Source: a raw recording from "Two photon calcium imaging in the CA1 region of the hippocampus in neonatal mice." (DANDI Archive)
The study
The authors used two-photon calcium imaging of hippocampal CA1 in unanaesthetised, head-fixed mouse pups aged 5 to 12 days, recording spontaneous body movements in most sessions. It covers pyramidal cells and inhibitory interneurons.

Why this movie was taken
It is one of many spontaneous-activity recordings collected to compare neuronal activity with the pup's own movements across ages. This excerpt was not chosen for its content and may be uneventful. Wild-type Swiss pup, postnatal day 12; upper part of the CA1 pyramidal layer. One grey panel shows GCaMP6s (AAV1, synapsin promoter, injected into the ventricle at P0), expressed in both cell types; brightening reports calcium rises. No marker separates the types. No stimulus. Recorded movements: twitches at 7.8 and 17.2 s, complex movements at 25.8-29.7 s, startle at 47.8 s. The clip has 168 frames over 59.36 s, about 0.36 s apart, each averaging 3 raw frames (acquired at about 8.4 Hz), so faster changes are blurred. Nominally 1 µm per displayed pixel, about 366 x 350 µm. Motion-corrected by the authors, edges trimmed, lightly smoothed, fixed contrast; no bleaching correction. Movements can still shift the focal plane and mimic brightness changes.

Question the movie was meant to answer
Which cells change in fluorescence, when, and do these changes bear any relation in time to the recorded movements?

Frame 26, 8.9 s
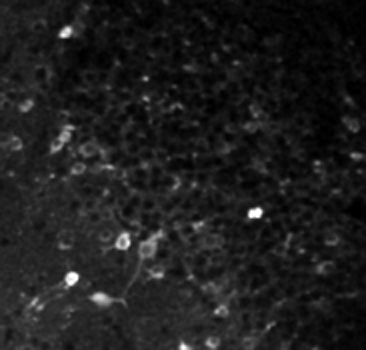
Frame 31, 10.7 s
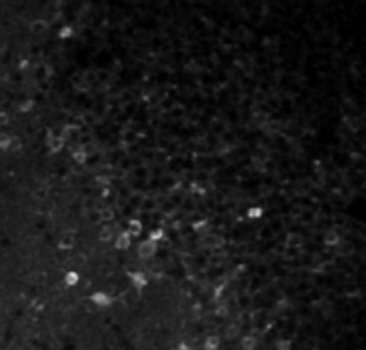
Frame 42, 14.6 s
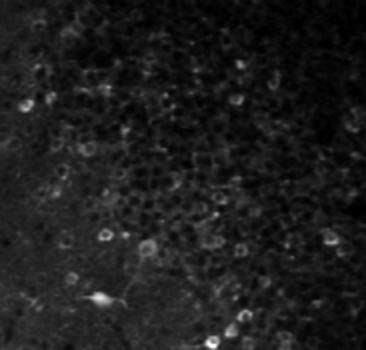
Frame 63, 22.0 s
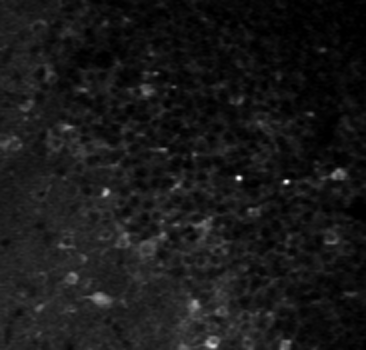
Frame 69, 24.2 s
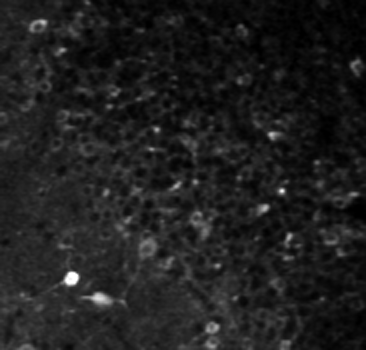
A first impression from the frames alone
One neuron lights with all four movements, for longer with larger movements. Seen: it brightens within about half a second of each movement (8.2, 17.4, 26.3, 48.0 s), briefly after twitches, for several seconds during complex movements, and for more than 3 s after the short startle. The startle response outlasts the recorded movement and peaks while the field falls quiet. It is not exclusive to movement: bright at 0-2 s, small at 37.7 s, bright again at 59.0-59.4 s. Known: local GABAergic cells can be driven by movement-related or arousal inputs, and inhibition onto somata grows at this age. Inference: its response length may scale with movement size or arousal, not with movement duration alone. Movement-locked focal shifts at 26.3 and 48.0 s could exaggerate onsets, but beaded processes and continued rise afterwards argue for calcium.

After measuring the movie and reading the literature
One hippocampal neuron answers all four pup movements
In one 12-day-old mouse pup, a single neuron, probably inhibitory, lit up within about half a second of 4 of 4 recorded movements and kept brightening for three seconds after the only startle, but four movements cannot show that its response grows with movement size.

What could not be tested comes first. Movement size was not measured, no red reference or interneuron marker is shown, and the clip holds two twitches, one complex bout and one startle. The claim that this neuron's response grows with movement size therefore has no adequate test here.

What is seen is clear. A triangular cell in the pyramidal layer brightened after 4 of 4 movements, 0.19-0.50 s after their recorded starts. Each first step was 0.6-1.1 times baseline, while about 100 quiet regions changed by a median of 3% or less. None of 160 time shifts reproduced four hits for this cell or any other region, so choosing the best cell does not explain it. One of 254 other regions also followed all four at a lenient threshold and none at a stricter one. The cell is not exclusive to movement: 3 of its 7 strong onsets had none recorded.

Time above half peak was 2.5 s after each twitch, 5.0 s in the complex bout and 4.3 s after the startle. The complex value is unsafe, because up to 90% of the soma is clipped and the depth probably changed. The startle value is cleaner. From 48.7 to 50.8 s tissue jitter was at baseline and quiet regions dimmed slightly, yet the cell rose a further 0.68 of baseline. Isolated transients decay in about 1-1.4 s, so slow indicator decay cannot produce this. Frame averaging cannot either.

This persistence is one event. Of 27 regions responding to that startle, only this cell was both long and late. Across four startles in three movies it was 1 of 76 responses, and long responses were about as rare after startles (6 of 76) as after twitches (14 of 287). The cell was also bright for the first 2.5 s of the clip without a recorded movement. Unseen limb movement, arousal, or spontaneous firing remain open. Its signal also tracks falls in field activity (correlation -0.53 with the rate of change), which may be cause, consequence or shared drive.

Movement locking in general clearly exceeds chance in 3 of 5 other movies, all at P8-9, and weakly in the two P12 ones.

The nearest paper, opened, is the source, PMC9363116. It reports that interneurons as a population are activated after movement at P10-12, and no overall difference between twitches and complex movements. This is a sound single-cell example of that effect. Only the post-startle persistence is unreported in the passages read, and it is unreplicated; counting startles and twitches over the full session would test it.

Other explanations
1. Focal shift makes the whole effect: about 5%. Against: quiet ROIs changed by a median of only -0.01 to -0.05 at each step while the target rose 0.3-1.3 F0. A partial effect on size is likely in the complex bout (jitter 0.27 at 27.4 s). No reference channel, so not excluded outright.
2. Chance choice of one cell: under 5% (0 of 160 shifts, any ROI). This treats the rigid set of four movement times as the only sample.
3. Coupling to a ~10 s field rhythm: about 15-20% as main driver. Its signal correlates -0.53 with the field's rate of change, beyond all shifts. Movement and field fall cannot be separated in one clip.
4. Indicator decay explains the startle response: about 5%. Isolated decays were 0.94-1.35 s, while fluorescence rose for 3 s. The fitted decay after the startle was itself slower, 1.73 s, with small later rises.
5. Spontaneous sustained firing that merely followed the startle: about 25% for the late part. The cell made a similarly long bright event at 0-2.5 s with no recorded movement; what preceded the clip is unknown.
6. Unannotated limb movement or raised arousal after 48 s: about 40% for the late part; low tissue jitter does not exclude it.
7. Spill-over from the neighbour at (204,233): excluded at movement onsets, where it was flat or falling; it may lengthen the tail after 32 s.

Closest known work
Nearest: PMC9363116 (opened, passages and several sections), the same dataset. Same: interneurons activated by movement at P10-12. Differs: population histograms rather than one cell across movement classes. Left as new: one cell's 4 of 4 locking, and one post-startle response outlasting tissue movement.
PMC7486410 (opened, passages): adult CA1, 9 of 9 early-born GABA cells recruited in locomotion, mostly for the whole period. Differs: adult, running, labelled.
PMC6428725 (opened, passages): adult CA1 oriens/alveus interneuron calcium signals in locomotion and immobility. Differs: adult treadmill, other layer.
PMC7438055 (opened, passages): the group's tool for inferring activity and cell type; not a movement result.
PMC10217913, PMC6374346 (abstracts only): neonatal rat early sharp waves, the first linked to myoclonic movement. Differ: electrical population recordings.

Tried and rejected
Against my reading: 3 of 7 strong onsets without recorded movement; opening event as long as a twitch response or longer; another ROI also 4 of 4 at the lower threshold; long responses hardly commoner after startles (6 of 76) than twitches (14 of 287; some after the 24.8 s twitch are confounded by a complex movement 2 s later); startle decay slower than isolated decays; only 2 locked ROIs in each other P12 movie; no twitch-complex difference in the paper.
Failed analyses: the first ROI screen omitted the target; the second dated onsets a frame early and scored it 2 of 4; corrected in a check. A check stopped on an error part-way and was completed in a check. Global frame correlation varies with activity and was not used as a focus measure. Row jitter detects the complex movement and startle but also rises at 21.7 s without annotation, so it is a rough proxy.
Data handling: 3-frame averaging limits onset timing to about 0.36 s and can make a brief gap look continuous, but cannot create a 3 s rise. Clipping flattens the complex response. The authors' x-y correction cannot remove depth shifts. The one-minute excerpt limits n to four movements and hides what preceded 0 s and followed 59.4 s. Single-plane imaging may miss process signals.

